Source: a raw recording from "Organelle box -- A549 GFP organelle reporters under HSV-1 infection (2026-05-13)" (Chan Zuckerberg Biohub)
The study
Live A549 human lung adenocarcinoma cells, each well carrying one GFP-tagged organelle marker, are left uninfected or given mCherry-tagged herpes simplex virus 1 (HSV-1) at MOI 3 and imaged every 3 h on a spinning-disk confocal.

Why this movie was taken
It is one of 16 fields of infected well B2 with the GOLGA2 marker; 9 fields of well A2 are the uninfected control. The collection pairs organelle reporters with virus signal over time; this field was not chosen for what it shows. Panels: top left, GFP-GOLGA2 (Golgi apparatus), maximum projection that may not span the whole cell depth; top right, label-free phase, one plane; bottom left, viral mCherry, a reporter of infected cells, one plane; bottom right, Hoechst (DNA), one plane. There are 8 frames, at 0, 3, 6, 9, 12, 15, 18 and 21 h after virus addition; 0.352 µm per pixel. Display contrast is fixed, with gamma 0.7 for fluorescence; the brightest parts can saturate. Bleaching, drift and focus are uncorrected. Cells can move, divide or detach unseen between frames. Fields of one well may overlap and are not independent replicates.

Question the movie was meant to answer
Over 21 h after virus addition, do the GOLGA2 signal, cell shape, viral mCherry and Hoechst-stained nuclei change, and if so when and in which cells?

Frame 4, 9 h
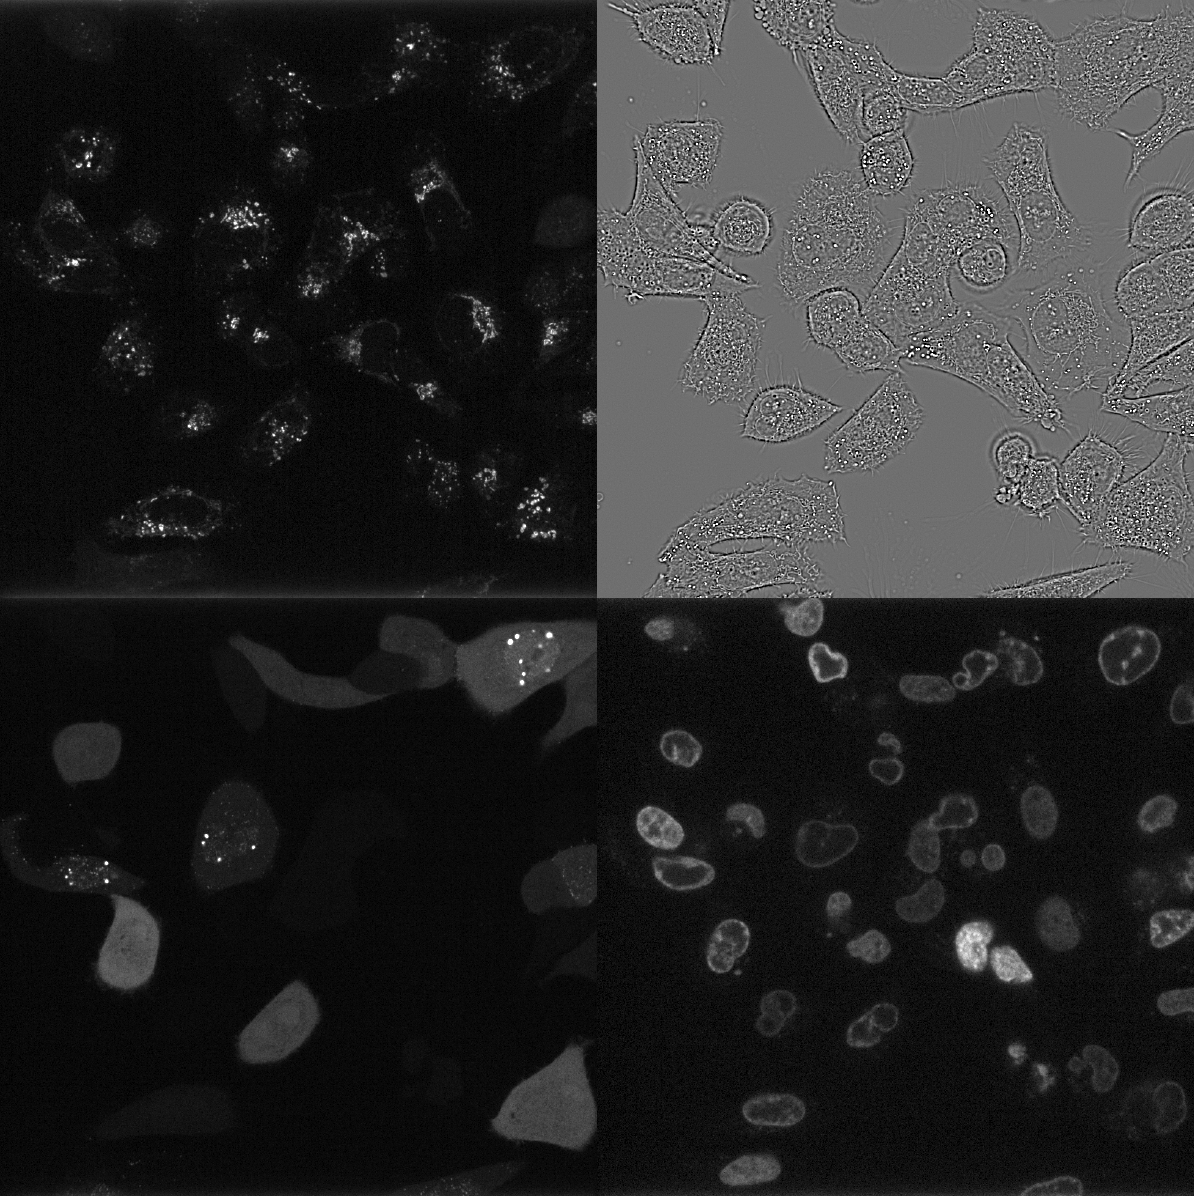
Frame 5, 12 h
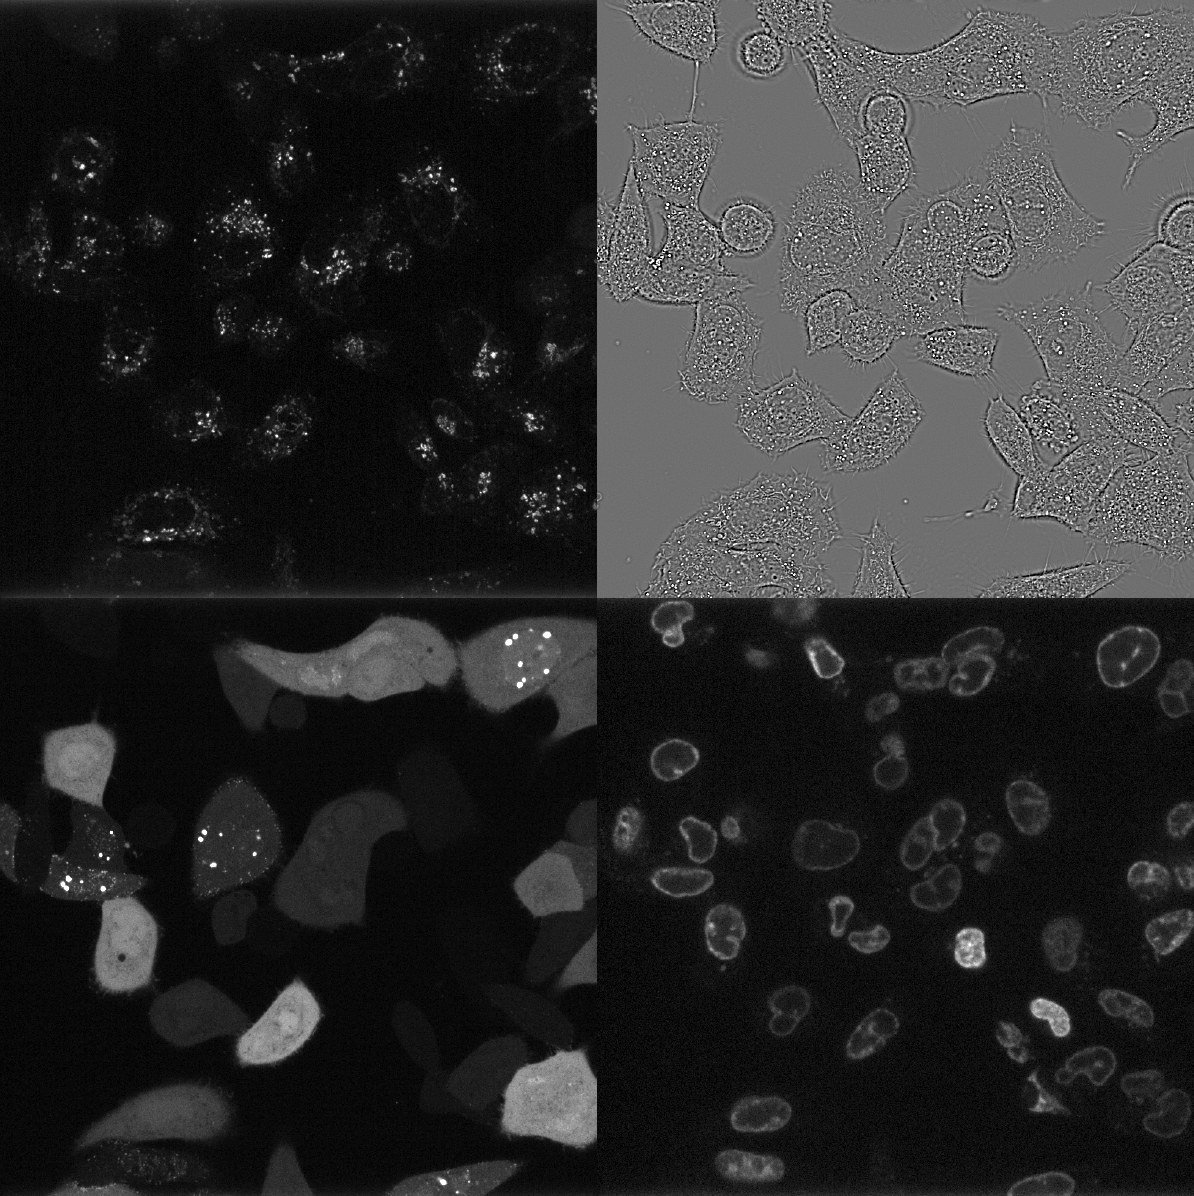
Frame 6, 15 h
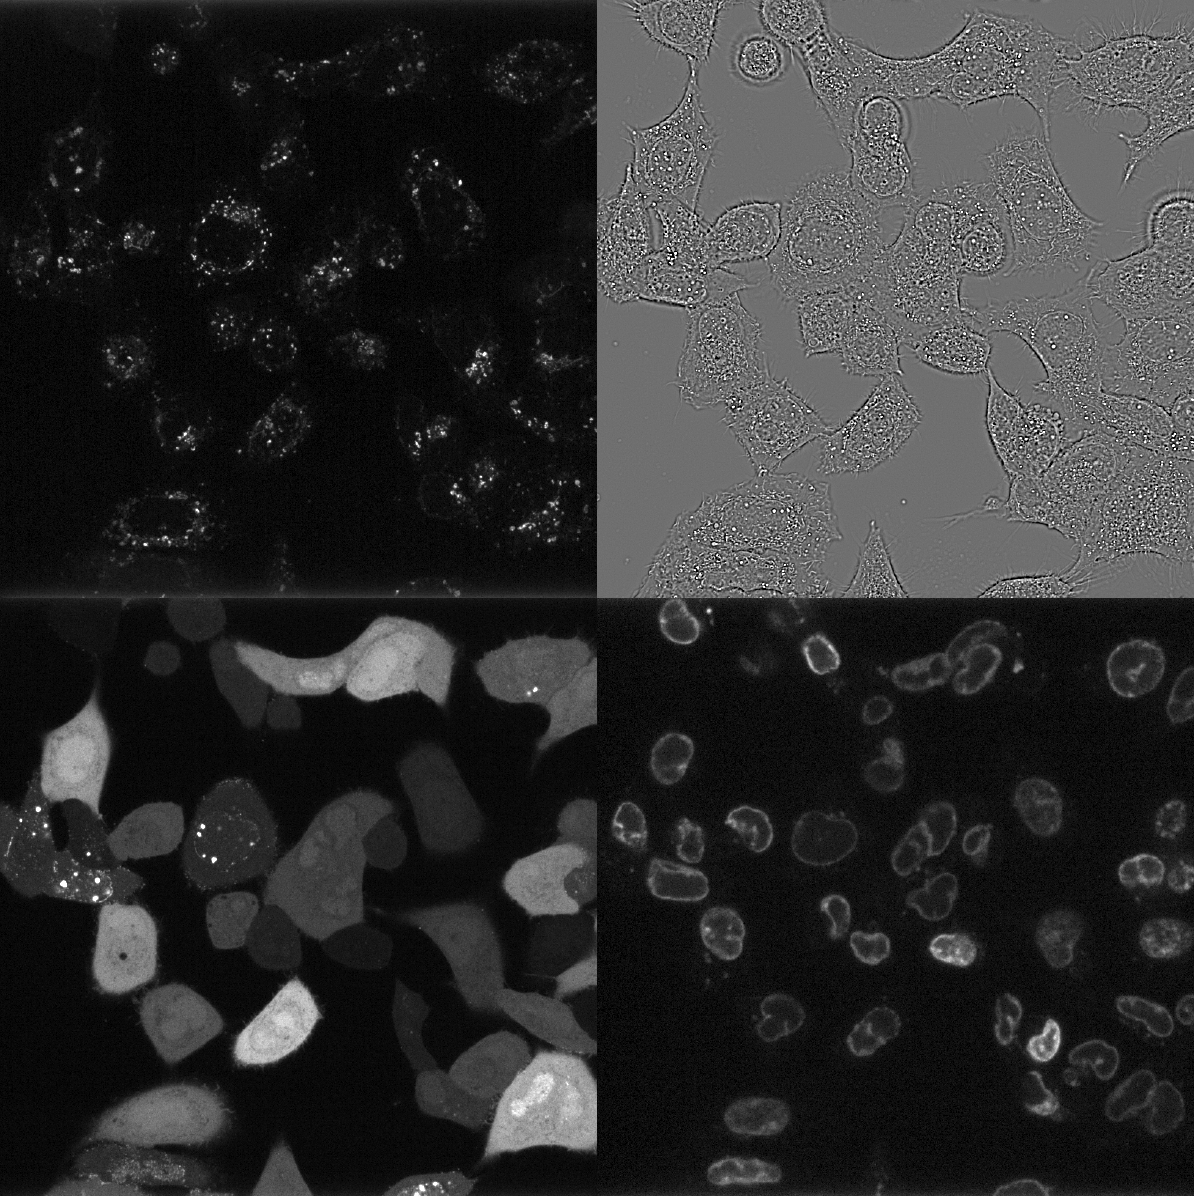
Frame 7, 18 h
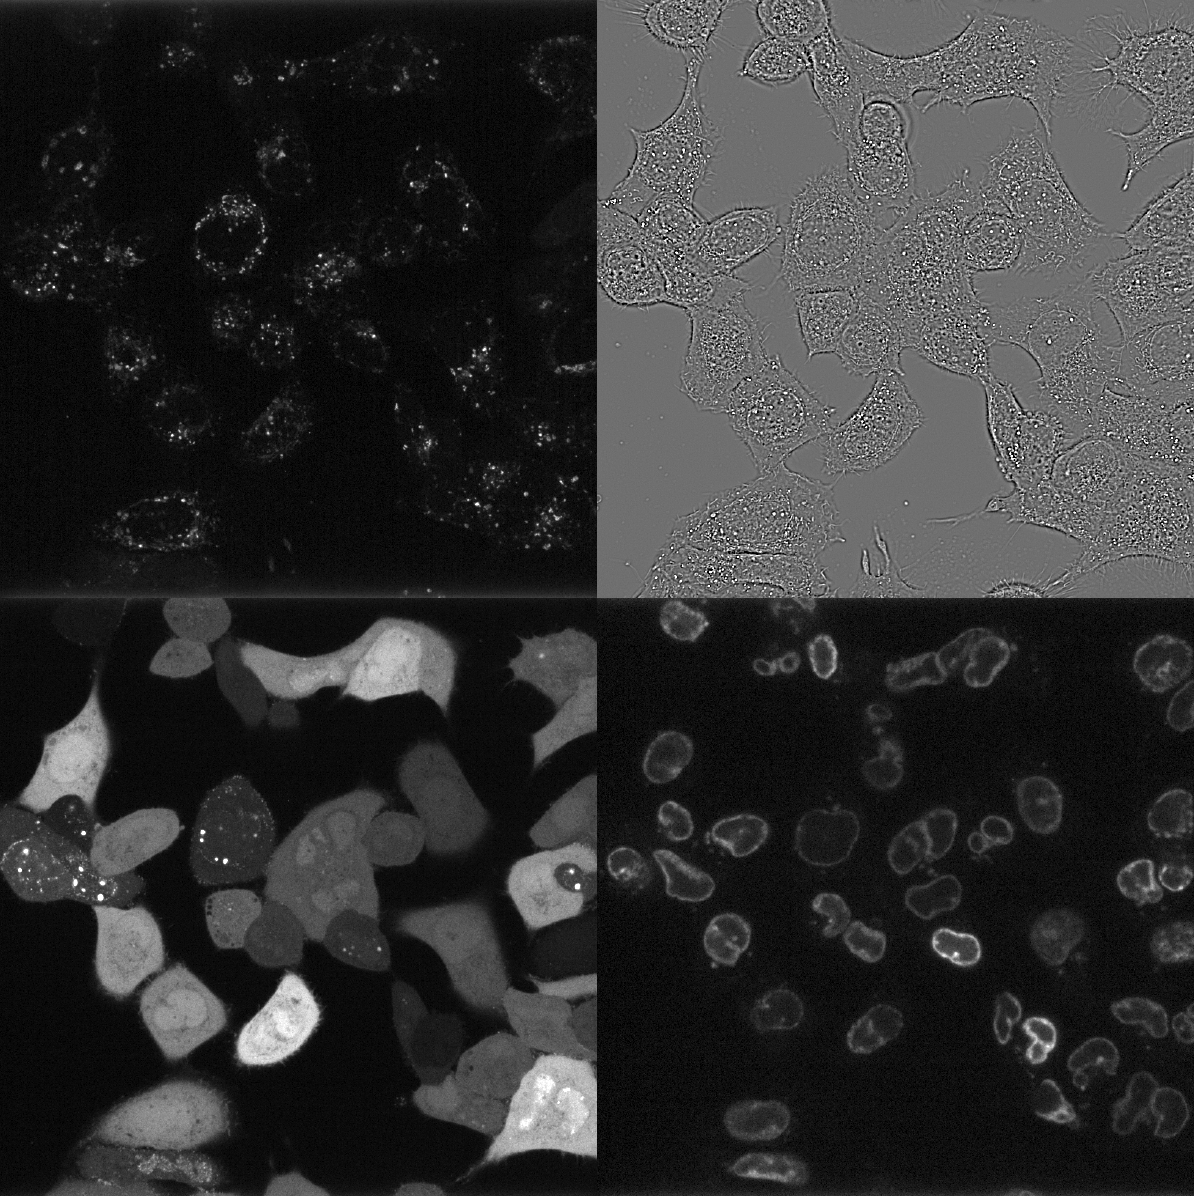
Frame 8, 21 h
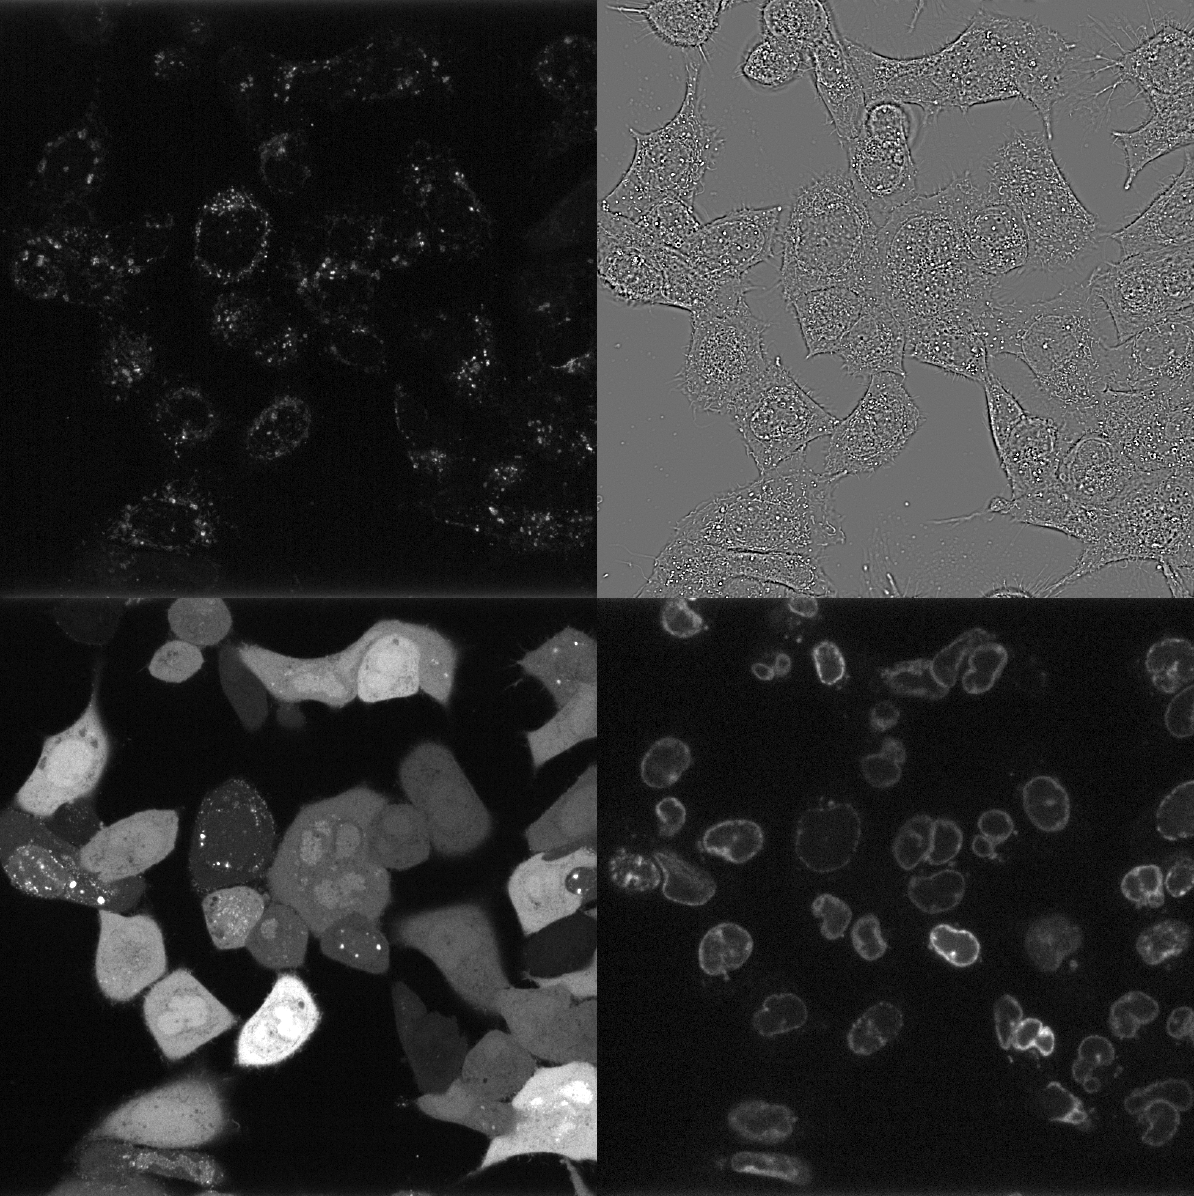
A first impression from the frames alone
Two viral reporter programs coexist, and they do not fall into one time sequence. Seen: by 9 h some cells carry bright mCherry foci over the nucleus with weak diffuse signal, while neighbours fill evenly without such foci. The centre-left cell stays dim and punctate to 21 h while others become many times brighter. A late starter in the centre develops foci at 18 h while still dim, but other late starters of similar brightness become diffuse without foci. A single early-to-late stage series therefore explains this poorly. Inference: mixed viral genomes (for example a tagged structural protein beside a free or truncated mCherry), blocked assembly, or a real host-dependent choice of where the tagged protein goes. The upper-right cell has both patterns, which would suit co-infection or a transition.

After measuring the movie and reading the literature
Infected cells: some form nuclear viral spots
In four filmed fields of one herpes-infected well, nearly all tracked nuclei gained diffuse red viral signal, but only 34 of 121 were also seen to carry bright round spots, which usually appeared within about 3 hours of first turning red.

The cause is untested: the tag, the stock's genomes and capsid markers are unknown. What is seen is that, in four fields of one infected well, 34 of 121 tracked nuclei gained strong mCherry foci, 69 stayed smooth and 18 were ambiguous. Two uninfected fields have none in 16 frames.

The foci are mostly inside the nuclear outline, often along the inner side of the marginated chromatin, and are poor in Golgi signal. This resembles capsid-protein assembly sites or aggregates, but that identity is inferred; the record says only that mCherry fills infected cells.

At matched diffuse brightness the distribution is two-humped, with 54 of 86 nuclei low, 11 intermediate and 21 high. Without matching, 25 of 116 tracks are intermediate, so the split is not absolute, and clipping narrows the upper hump. Clipping, gamma and resizing cannot create foci that controls lack; injected foci of comparable strength were recovered in smooth nuclei, while faint ones were not. The single mCherry plane could hide some foci. The Golgi image is a projection, the mCherry is not.

A simple stage series fits poorly: 29 of 34 foci tracks were strong at onset or the next frame, later conversion was 5 in 213 intervals, and 56 of 69 smooth tracks were followed for 9-15 h. Lower thresholds give more late conversions, and the upper-right cell lost most foci, so transitions do occur. With 3 h sampling a brief stage would be missed.

The first reader's picture needs two corrections. Foci cells are not generally dimmer for 9 h after onset, although a lower late plateau is suggested. And foci are superposed on diffuse signal rather than replacing it. A further link: nuclei with onset by 9 h form strong foci promptly in 24 of 72 cases, against 4 of 47 later ones (p=0.002). It survives merging of likely syncytial nuclei and threshold changes, but weakens to p=0.03-0.05 in two of three brightness-matched windows. The wells are not replicated and nuclei are not fully independent.

I favour, narrowly, one capsid-type fusion that condenses in earlier or more productive infections. Nearest is PMC3432071, where tagged VP26 aggregates in only part of a population. Against it, margination does not clearly differ and the late plateau is lower in foci nuclei. A mixed stock is almost as likely. Only the onset alignment and early-starter bias remain as new, and the phenomenon itself is of a known kind.

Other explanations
1. Mixed genomes (structural fusion plus free, cleaved or truncated mCherry) with co-infection at MOI 3: about 38%. For: mostly early fixation, brightness uncoupled from foci, lower late plateau in foci nuclei, early starters may carry more genomes. PMC5977239 reports reversion of some capsid-tagged viruses to non-fluorescent virus, a precedent for instability but not for free mCherry. Against: no clear foci-only class without diffuse signal. Needs sequencing or plaque purification: not possible here.
2. Single stage series as sole cause: about 7%. For: 5 late conversions, more at lower thresholds, 25/116 intermediate tracks, and the upper-right cell losing foci. Against: 29/34 appear by the next frame; 56 of 69 smooth tracks were followed for 9-15 h. A stage under 3 h, or one never reached by abortive cells, remains open. Needs 15-30 min sampling.
3. Foci out of plane: about 5%. Hoechst edge sharpness does not differ (all p>0.09) and strong nuclei have a median maximum of 17 foci, but mCherry is one plane and no stack was available. The upper-right loss may be focus or shape change.
4. Golgi, bleed-through, display or decoding artefact: about 2%. Clean controls and Golgi-poor foci.
5. Pre-set host state: about 3% alone; area and Hoechst do not differ at 6 h, other host features were not tested.

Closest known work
PMC3432071 (opened, passages and about 12,000 characters) is nearest: HSV-1 with fluorescent VP26 forms nuclear aggregates in a fraction of Vero cells (25% at 6 h to 70% at 10 h for one GFP strain; few for mRFP). Same: intranuclear bodies in only some cells of one stock. Differs: fixed cells scored at MOI 10, no onset-aligned tracks. Left as new: only the per-nucleus onset alignment and the early-starter bias, in one well with an unidentified tag.
PMC10901367 (opened, passages): single-cell live HSV-1 with mCherry-VP26 as late reporter; higher dose gives earlier onset and more late progression. Differs: in the passages read, red is scored present or absent, not by pattern.
PMC5977239 (opened, passages): VP26-mNeonGreen HSV-2; aggregates and reversion of earlier viruses, occasional whole-cell fluorescence in rounded cells. Differs: no per-cell time course.
PMC9241892 (opened, passages): HSV-1 OK14 mRFP-VP26 puncta; cells with extensive fluorescence aggregation were excluded. Differs: entry assay.
PMC5676043 (opened, passages): single-cell HSV-1 variability and host-protein nuclear foci. Differs: no viral mCherry localisation.
PMC12153267, PMC12716837, PMC9431706: not opened, search entries only.

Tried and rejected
First segmentation script returned nothing, replaced. Foci cells as a generally dim class: rejected at matched age to 9 h. Golgi or bleed-through origin: rejected. Focus difference by Hoechst sharpness: not supported. Spatial clustering: 0.32 v 0.27 expected, p=0.31, weak power. Chromatin margination: no clear difference. Field overlap by template matching: uninformative, positive control no better than unrelated fields. Limits: automated nuclei split or merge some syncytia (merging only reduced 121 to 117 units, so syncytia may be under-merged), border nuclei are dropped, onset before a track begins was read at a fixed position, thresholds were set by eye, and several tests were run without correction.

